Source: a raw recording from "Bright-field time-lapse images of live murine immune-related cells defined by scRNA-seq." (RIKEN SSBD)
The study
Single live mouse cells were filmed in bright field, then isolated by an automated cell picker and profiled by single-cell RNA sequencing, which gave each cell its type. One set covers three cell lines (T cell, leukemia, hematopoietic progenitor); the other covers primary CD4+ T, CD8+ T and B cells from blood.

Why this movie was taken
It is one of many recordings in a collection linking the appearance of live cells to their sequenced type; it was not chosen for any event. It shows one cell typed as the T cell line, imaged in a mixture of the three lines (inferred from the file name). Nikon Ti2-E inverted microscope, 20x objective, one focal plane, no fluorescent marker; grey levels are optical contrast and depend on focus. 30 frames, 1 min apart, 0 to 29 min. The field is 32 x 32 µm, enlarged 4x to 0.08 µm per pixel, so fine detail is interpolated. The crop appears re-centred on the cell in each frame (inferred), so travel across the dish cannot be read. No treatment is recorded; medium, temperature and substrate are unknown.

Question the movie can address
What do the outline, size and internal texture of this cell look like over 29 min, and do they change or stay the same?

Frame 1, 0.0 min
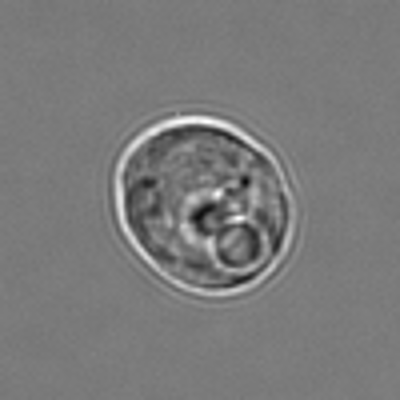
This is a single living cell of a mouse T cell line, a lymphoid cell that normally grows in suspension. Its membrane is held under tension by a thin actin cortex, which rounds the cell when nothing polarises it. In cycling lymphoid lines a large nucleus fills much of the cell, with mitochondria and vesicles in the thin surrounding cytoplasm. With no marker, contrast comes from refractive index and focus, so organelles can only be inferred. The recording asks how stable this cell's shape and interior are over half an hour, without any applied stimulus on record.

At the start the cell is intact and at rest in outline: smooth, slightly oval and about 14 µm across, large for a lymphocyte but plausible for a proliferating line. It has no protruding front, trailing uropod, blebs or cleavage furrow. The finely textured region away from the inclusions is probably nucleus, though no clear envelope shows. The cell also holds a sharply bounded, round compartment about 4 µm wide near one edge. A fluid-filled vacuole, a macropinosome, a lipid droplet or an engulfed body could look like this, because a border's contrast at one focus does not show whether the contents are dilute or dense. Beside it lie a second curved structure and dark granules, perhaps other vesicles of the same kind. Whether this reflects active uptake, storage or stress cannot be told from one frame.

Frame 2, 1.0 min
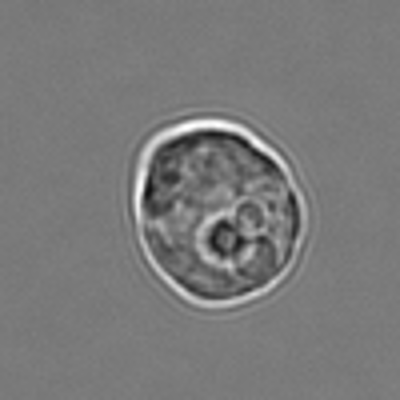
The T cell's inclusions have changed depth relative to one another while its cortex shifts slightly. The curved structure noted earlier now closes into a ring, so it is a second round compartment, about as dark-centred and thick-rimmed as its visible part was a minute ago. A third, about 2 µm wide, is distinct beside it, where only granules and curved edges showed before. The large compartment has lost its crisp border and nearly all its contrast but still lies in the same cluster. A transparent body is almost invisible in bright field at exact focus (PMC3928359), so fading need not mean that it has left the focal plane or lost its contents. A small roll of the cell, cytoplasmic stirring or vesicle transport could each shift these depths; fusion, fission or new uptake cannot be claimed.

The outline has become more angular, with a flatter flank and a faint shoulder, and its long axis has turned by about 20°, but its length and width have hardly changed. Local changes in actomyosin tension could do this, as could rolling. The membrane remains intact, without blebs or a sustained protrusion, so there is no sign yet of directed crawling.

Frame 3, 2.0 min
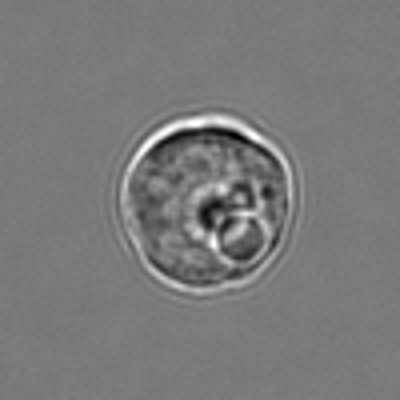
The T cell has kept its large compartment and rounded up again, so the past minute's changes look reversible. The compartment's sharp, complete border is back at about the same 4 µm width. Its fading at 1 min was therefore probably a change in depth, through vesicle movement, a small roll of the cell or focus drift, and not collapse or fusion.

The second compartment opens from a ring into a crescent only where the large one's border crosses it, while its dark rim and pale halo keep their earlier width. The two bodies therefore overlap in projection, lying at different depths, and the second has not opened or emptied. The smallest keeps a faint ring but now has a bright core, which a depth change could also produce. The three stay clustered on one side of the cell, perhaps held there by the nucleus or by microtubules.

The cortex has lost its flattened flank, leaving the cell nearly circular and about 13.5 µm across, with only a slight shoulder. That fits a brief tension fluctuation or a roll, with no lasting polarity.

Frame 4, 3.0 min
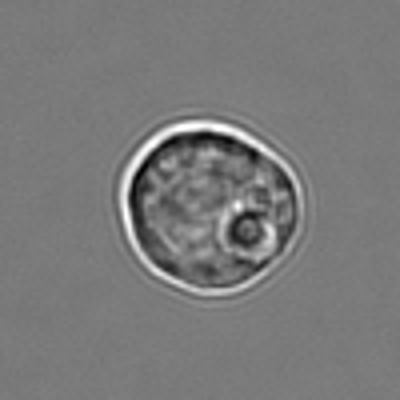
The T cell is gently reshaping, and its large compartment has dropped out of view while the second has come clear. The body that now stands out has the thick dark rim and broad halo that marked the second compartment from the start, much tighter than the large one's border, and it lies about as far from the faint smallest one as before. The large compartment is probably hidden behind it, where the halo is broken toward the margin, or close to exact focus, where a transparent body nearly vanishes. A small roll that stacks the two along the viewing direction would explain this; loss of the large one is possible, but nothing bursts or empties.

The cell now tapers slightly toward the side holding the cluster, with a flattened flank leading to a blunt end, and is still about 14 µm long. Uneven cortical tension could produce this, as could a roll that presents a different profile. A similar shoulder at 1 min relaxed within a minute, so this is not yet polarity, and there is no thin protrusion. The rim has also strengthened nearly all round, which fits a change in focus or cell height.

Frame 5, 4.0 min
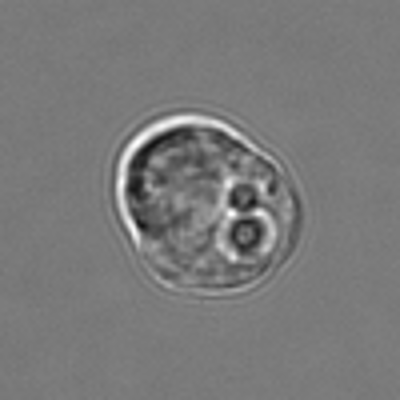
The T cell is becoming more asymmetric at its margin, and the flank that flattened a minute ago has stayed flat, so this deformation has outlasted the earlier brief one. The cell has lengthened to about 15.5 µm. Its rim remains strong over one rounded side but has weakened over roughly a third of the circumference on the compartment side, with a slight notch where the strong part ends. A uniform focus shift would not explain such uneven change. The weak side has probably thinned, tilted or bulged where the cortex relaxed. A pale, granule-poor margin now lies outside the compartments, which could be organelle-free cytoplasm in a low, broad bulge, though no sharp bleb or crawling front is visible.

Two round compartments sit side by side: the second, with a nearly complete halo, and the smallest, with a core about 2 µm wide. The large compartment is still not seen, so it probably remains stacked with the second or near exact focus. The two visible bodies stay about 3 µm apart, centre to centre, as before, which suggests a shared tether or confinement by the nucleus.

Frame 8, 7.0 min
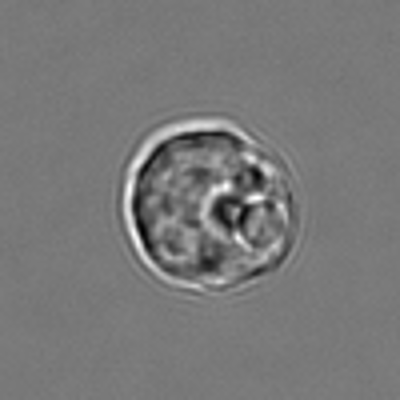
The T cell has remodelled its soft side and become rounder, while its large compartment has reappeared from behind the second. The weak-rimmed margin spread over nearly half the circumference at 5 min, with a rim-like band running inside the outer edge along part of it. By 6 min the rim was nearly continuous, but at 7 min it has weakened again over a shorter arc beside the compartments, with a small step on each side. This fits a broad, low bleb, where membrane lifts from weakened actin cortex until actomyosin rebuilds beneath it. Blebs in other cells grow in 10 to 30 s and retract in 1 to 2 min (PMC4632591), so frames a minute apart could mix separate events; rolling could contribute. The cell is again about 14 µm across, without a crawling front.

At 6 min a bright crescent emerged on the outer side of the second compartment, and by 7 min this had become the sharp-bordered large one, about 4 µm wide, near the margin and partly overlapping the second. The smallest still lies near the flank. The large compartment was therefore hidden from 3 to 5 min and had not fused or emptied. Rolling or stirring probably separated the bodies in projection.

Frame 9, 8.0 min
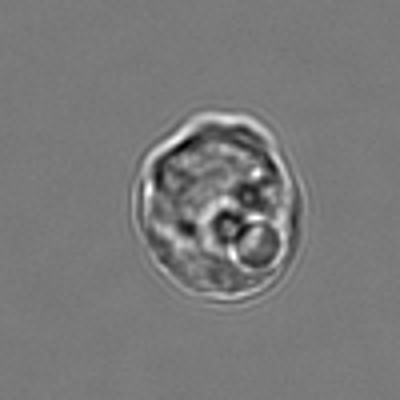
The T cell is deforming at a new place on its cortex, about a quarter turn from the margin that softened earlier. A low, broad bulge roughly 7 µm wide now stands out between a shallow dip on one flank and a gentler shoulder on the other, and the cell has lengthened by less than 1 µm while narrowing slightly. Thin bands run inside part of the bulge, parallel to its edge, as expected if membrane lifts off a cortex left behind, though membrane folds or overlapping cell layers could look similar. The earlier weak arc has regained rim contrast only where it meets the bulge. It is still faint beside the compartments, and a second faint stretch has opened on the opposite flank, so repair is not yet shown and a tilt of the cell is a real alternative. Shifting sites suggest fluctuating actomyosin tension more than a fixed front.

The three compartments have moved together, about 1.5 to 2 µm away from the bulge, keeping their order and contacts. This supports a shared tether or confinement; cytoplasmic flow or a cell roll could carry them. The largest remains about 4 µm wide with its border complete, so no fusion is evident.

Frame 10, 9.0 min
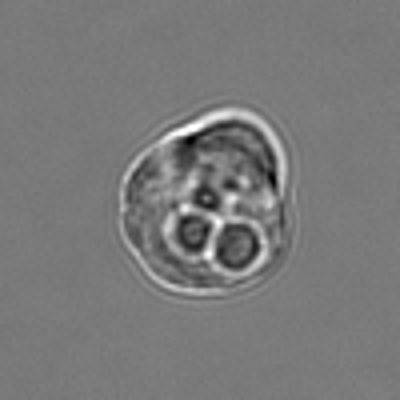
The T cell's cortex is still remodelling: the bulge has shifted sideways rather than relaxing. It is now a smoother dome about 8 µm wide, displaced toward the flank nearest the large compartment, and it ends there in a clear step. Bands still run inside its edge, so a spreading bleb over a residual cortex remains plausible. The margin below the step still has little rim contrast, so the cortex there has not visibly recovered.

The compartments have shifted away from that flank by unequal amounts: the two smaller by 2 to 3 µm, the largest by less than 1 µm. The two largest have gone from overlapping to lying side by side, and the second now shows a complete border. This confirms two separate bodies in contact, unfused. The second and smallest moved as a pair and stayed 3 µm apart, so any tether holds those two more closely than the largest. A roll of the cell could account for both the unequal shifts and the displaced bulge, since objects at different depths move differently in projection; cytoplasmic flow into the bulge could contribute.

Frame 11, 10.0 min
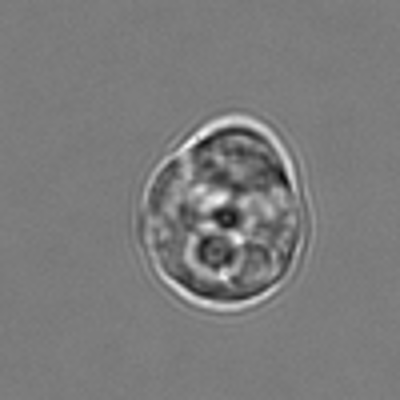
The T cell's large compartment has probably changed depth again, as at 1 min. Its sharp border has faded to a faint ring beside the second compartment, which keeps its thick halo, about 4 µm wide. The ring has shifted sideways only slightly, and no combined larger outline appears, so a change in depth explains this better than fusion or rupture. Since a transparent body has least contrast at exact focus (PMC3928359), the large one may now lie close to the focal plane while its neighbours lie off it. A small roll or independent vesicle motion could do this, but partial loss of contents cannot be excluded.

The bulge persists as a broad end of the cell, about 9 µm across, with its step smoothed into a tapering flank. Granular texture now lies close beneath its margin and the parallel bands are less distinct, which fits cytoplasm filling an older bleb but equally a rotated cell lobe. The rim is strong at both ends yet weak along both flanks, suggesting tilted or sloping sides. No cleavage furrow or thin crawling front is visible.

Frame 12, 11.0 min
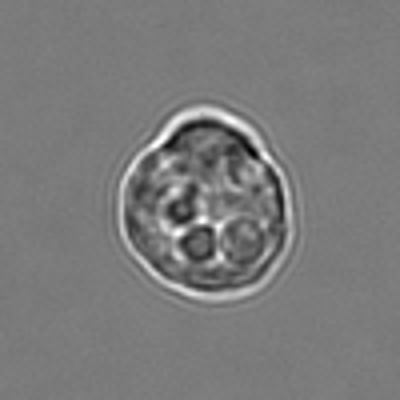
The T cell still holds its large compartment intact: the border is visible again at its earlier width of about 4 µm, so the fading at 10 min was probably a change in depth, and lasting loss of contents is now unlikely. The second compartment stays in place beside it with a thinner, more angular outline, perhaps flattened by crowding, though focus could contribute. The smallest has moved about 2 µm by swinging around the second, and the two remain 3 µm apart. The largest, by contrast, is now farther from the smallest. The smaller pair therefore seems to be held in contact but free to pivot; motor-driven transport or stirring could do this, and so could a roll.

The cortex has drawn in the bulge's base on the flank nearest the large compartment, leaving a narrower cap, about 8 µm across, with a shoulder on each side. Rim contrast has returned along both flanks. This fits actomyosin rebuilding beside the bulge, but a cell tilting back would look similar. The bulge has lasted at least three minutes, longer than the 1 to 2 min in which blebs usually retract (PMC4632591), so a slower lobe or a tilted cell end is at least as likely as one bleb. It has not become a crawling front.

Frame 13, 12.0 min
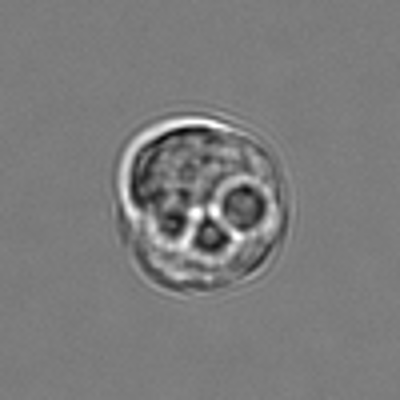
The T cell has probably turned as a whole by about 30 to 40°, carrying its compartments and deformed cortex with it. The three compartments swung by about 30 to 35° around the cell centre in the same direction as the bulge, which moved about 40°, and they kept nearly the same centre-to-centre spacing. This fits rotation of a loosely attached cell better than separate vesicle transport, although circulating cytoplasm could also turn the cluster.

The large compartment has regained a strong border at its usual width of about 4 µm, so it is intact; its thicker halo suggests that its depth has changed again. The second now looks wedge-shaped where it meets both neighbours, as if squeezed or partly overlapped; none has merged.

The narrow cap has broadened into a lobe about 10 µm across that ends in a step on one flank, while the rim has weakened around the whole compartment side, about half the circumference. Cortical relaxation and cell tilt could each explain this. The cell is rounder, without a cleavage furrow or crawling front.

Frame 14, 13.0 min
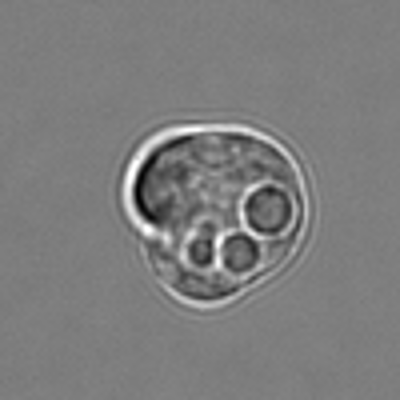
The T cell's three compartments are separate round bodies. The second has changed within a minute from a wedge to a nearly complete circle about 3 µm wide. Its wedge shape at 12 min was therefore probably produced by overlap or depth rather than lasting squeezing. The largest keeps its complete border at just under 4 µm, with no sign of fusion or emptying. A small, faint ring now caps the smallest body on its inner side; it could be another vesicle or a bud, but one plane cannot tell.

The cluster has swung about 20° and moved toward the flank beside the largest body, while its spacings changed by less than 1 µm. A small roll fits, though cytoplasmic flow could contribute.

The cortex has regained strong rim contrast over most of the cell, except just beyond the step, which has become a sharper notch. The opposite flank is flattened, so the compartment side tapers to a blunt end. Uneven actomyosin tension or tilt could explain this; a one-sided notch is weak evidence for a cleavage furrow.

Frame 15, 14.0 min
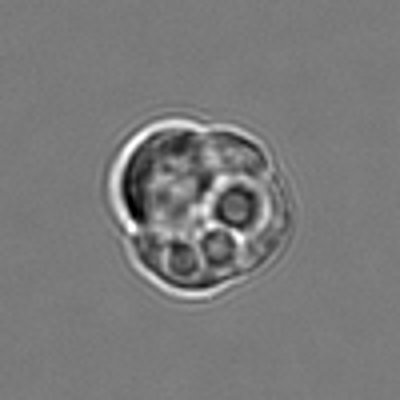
The T cell's cortex is becoming more uneven. A new indentation divides the previously smooth side away from the compartments into two broad lobes, and a second break in the rim leads to a low, weakly refracting bulge beside the largest compartment. Bands inside that bulge fit membrane lifting from relaxed cortex, though overlapping folds could look similar. The older notch has become shallower as rim contrast returned beyond it, so the weakness has probably moved to another site, as between 4 and 9 min. The indentations are not opposed around a waist, which argues against cytokinesis, and no fragments separate.

The largest compartment has moved inward by over 1 µm, leaving room for the bulge, while the smallest has approached the margin. The largest one's thicker border and the coarser texture across the cell suggest a shift in depth or focus, not shrinkage or chromatin change. The small ring beside the smallest body is no longer distinct; fusion with that body, which looks slightly wider, is possible, but so is lost focus.

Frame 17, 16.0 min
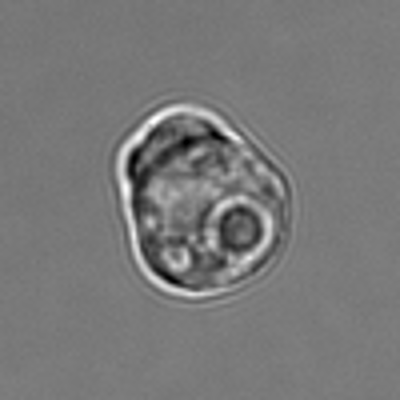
The T cell has pushed out a new cap at the end away from the compartments, and its smallest compartment has probably crossed the focal plane. By 15 min the two lobes there had joined into one angular face while the older flank notch deepened. By 16 min that notch had smoothed into a nearly straight flank, and a cap about 8 µm wide and 2 to 3 µm high stood out. A dark arc across its base fits cortex left behind a bleb. The nucleus is a strong alternative, however: another cell of this line, filmed the same way, shows similar dark arcs along the edge of a round nucleus. Because the notches were transient, cytokinesis is now less likely. The low bulge beside the largest compartment has flattened, but the rim there is still broken over about a quarter of the circumference.

The largest compartment persists without clear enlargement. The smallest lost definition at 15 min, and a bright-centred body now lies near its earlier position. A transparent body turns from dark to bright, through near invisibility, as it passes through focus (PMC3928359), so this is probably the same compartment at another depth. The second faded at 15 min and is not seen at 16 min, perhaps on the same path. Since the cell rim has not reversed, a roll or tilt fits better than focus drift.

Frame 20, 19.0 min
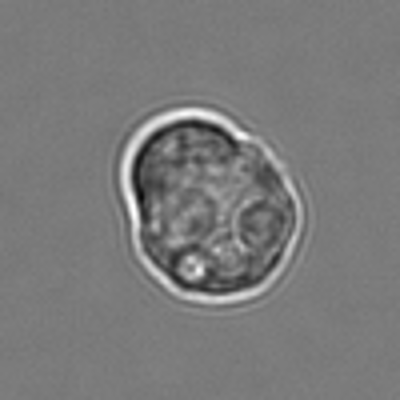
The T cell has repaired or turned away its long-softened flank, and its large compartment is probably crossing the focal plane. By 17 min the cap had flattened and its dark basal arc was gone, with granular cytoplasm reaching the margin. This fits a bleb that filled or was drawn back, though a nucleus moved by a roll is as likely. The flank on the large compartment's side was still weak at 17 min, as it had been since 14 min, though over a shorter arc. By 18 min a faint outer edge lay beyond an inner band, as expected of membrane lifted off cortex, and by 19 min its rim was continuous. Recovery thus took several minutes in all, the last step under one.

The cell is now almost 16 µm long, with a shallow notch on each flank below a domed end. The notches roughly oppose each other, but a waist still about 11 µm wide, seen in only one frame, is weak evidence for cytokinesis.

The large compartment stayed dark-cored and about 4 µm wide until 18 min, then faded to a ring of similar width, as a transparent body does near exact focus. A faint pale body between it and the bright smallest one is probably the second compartment, out of sight since 16 min. The faint oval deeper in the cell is more likely nuclear or cytoplasmic texture.

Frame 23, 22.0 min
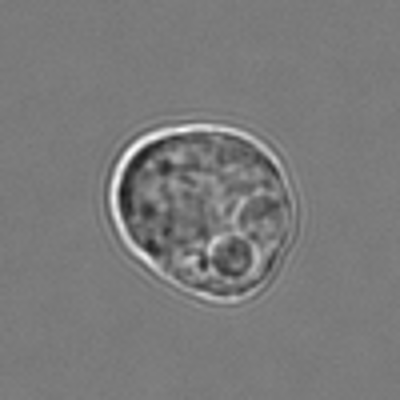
The T cell has released the tension that indented it and rounded up, which argues against the notches being a cleavage furrow. Both persisted at 20 min, when the cell reached 16 µm, became shallower and unequal by 21 min, and by 22 min the cell was a smooth egg shape about 15.5 µm long, tapering gently toward the compartments. Relaxing actomyosin could do this, as could a roll. The rim, continuous at 21 min, has now weakened over about 70° beside the large compartment, where there is a slight dent; the cortex may be softening there again, or that side may have tilted.

At 20 min all three compartments were separate, lined up along the tapered end, and all had pale cores inside dark borders, the reverse of the largest one's look at 18 min. Their border widths were unchanged and the cell's rim kept its usual contrast, so the cluster has probably passed through the focal plane within the cell, by a roll or tilt, without changing its contents. All blurred at 21 min. The middle one then returned dark-cored, with a sharp border nearly 4 µm wide, beside the fainter large one. The same border width in both contrasts argues against swelling or fusion. The smallest is now unclear.

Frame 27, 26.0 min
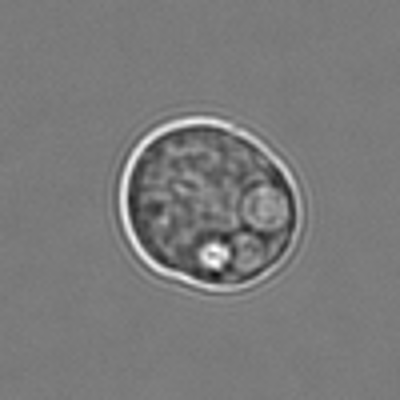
The T cell's cortex has probably given way and recovered again on the flank beside the large compartment. Its rim, already weak at 22 min, was broken there at 23 min, a faint outer edge lay beyond granular cytoplasm at 24 min, and the rim was nearly continuous by 25 min. This fits a low bleb lasting about two to three minutes before actomyosin rebuilt beneath it, close to the retraction time of blebs in other cells (PMC4632591), though a roll is possible. The cell is now rounder, about 14 µm across, with only a shallow, recurring dent on the opposite flank.

All three compartments persist in a row. The middle one turned from dark-cored to pale between 22 and 24 min, was lost from view at 25 min and is pale again now. The large one was faint at 23 to 25 min and then became clearly pale with a dark border. Their border widths are unchanged throughout, so they are changing depth, by a roll or cell height change, and not swelling or emptying. The smallest has reappeared as a strongly refracting body about 2.5 µm wide, conspicuous since 23 min, and stays about 3 µm from the middle one. It could be a lipid droplet or dense lysosome, but different depth could also explain its brightness.

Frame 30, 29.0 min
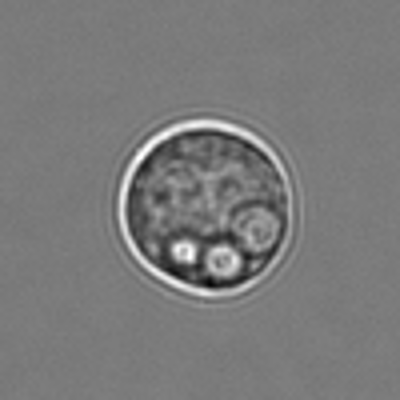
The T cell ends nearly circular, about 13.5 µm across, so its cortex has again lost its local deformations without settling into a polarised shape. The shallow dent is gone by 27 min, and the flat flank and small step near the large compartment smooth out by 29 min. Actomyosin tension evening out would explain this, as would a small roll.

The three compartments have swung together by about 20 to 35° around the cell, which favours cell rotation or cytoplasmic flow over independent transport. The large one vanished at 27 min and returned about 4 µm wide, so its depth probably changed. The smallest looked two-lobed at 27 min, probably through overlap with the middle one, and is a single body by 28 min, so division is not shown. The middle body now refracts as strongly, so brightness does not mark the smallest as a lipid droplet.

Over 29 min, size and the persistent compartments changed little, while outline and apparent depths kept fluctuating. Fresh macropinosomes in macrophages lose most of their volume within 15 min (PMC9203271), so the unchanging borders here weigh against newly formed ones. No division, directed crawling or fragmentation was seen.

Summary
This lymphoid cell's shape probably reflects a balance between internal pressure and a contractile actin cortex under its membrane. Where the cortex weakens, cytoplasm can push out a low bleb until actomyosin rebuilds and draws it in. The cell began smooth and about 14 µm across (0 min), then deformed repeatedly: a softened margin at 4–7 min, a bulge at 8–12 min that narrowed to a cap at 11 min, notches and lobes at 13–15 min, and a cap over a dark basal arc at 16 min that had flattened by 17 min. The flank beside the large compartment was weakly outlined from 14 to 18 min and again at 22–24 min, recovering each time, and the cell was nearly circular by 29 min. Three round compartments of unknown kind stayed clustered on one side and kept their widths. The large one was hidden at 3–5 min. Between 14 and 20 min all three turned from dark-cored to pale-cored, the smallest first, and after a brief return of the middle one at 22 min they ended pale. The cell's rim did not reverse, so the cluster probably passed through the focal plane as the cell rolled. The cell neither divided, fragmented nor formed a sustained crawling front.

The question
The movie answers this partly. Outline is answered most clearly: the cell is smooth and slightly oval at 0 min, capped or angular at 11 and 16 min, and nearly circular at 29 min, so its shape changes reversibly. Projected area stays within about 10% of its mean; the cell is about 14 µm across at both ends and at most 16 µm long, at 20 min. Volume is unknown. Internal texture changes from minute to minute, but the compartments persist, the largest about 4 µm wide throughout. A transparent body is faintest in focus and reverses contrast across it (PMC3928359), so most of their changes in look fit depth, not remodelling. What they contain stays unknown. Three other cells of this line filmed the same way have a similar size and rounded shape, but none shows a cluster of three; one holds a single round body about 5 µm wide. The cluster is therefore not a constant feature of the line.

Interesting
1. The rim weakened and the outline bulged at shifting sites, recovering within minutes. This could mean fluctuating actomyosin tension without stable polarity. I am confident of the shape changes and less sure that they are blebs: blebs elsewhere grow in 10–30 s and retract in 1–2 min (PMC4632591), too fast for frames a minute apart, and the 8–12 min bulge lasted longer. The dark arc at 16 min could also be the nuclear edge. Filming F-actin, membrane and nuclear reporters in 3D, with and without myosin II inhibition, would test it.

2. The compartments persisted without demonstrated fusion, and the two smaller stayed about 3 µm apart, centre to centre, whenever both could be placed clearly, as if tethered. They could be swollen endolysosomes, lipid droplets, engulfed bodies or long-lived vacuoles. Fresh macropinosomes are less likely, since in macrophages these shrink to a fifth of their volume in 15 min (PMC9203271). Fluid-phase dextran uptake, LysoTracker and a neutral-lipid dye would distinguish them.

3. The compartments swung in the same direction as the bulge by about 30–40° at 12 min, and together again by 20–35° before 29 min. With the contrast reversal, this makes whole-cell rolling likely but unproven; circulating cytoplasm is the alternative. Tracking sparse surface beads with a nuclear dye in 3D would separate them.

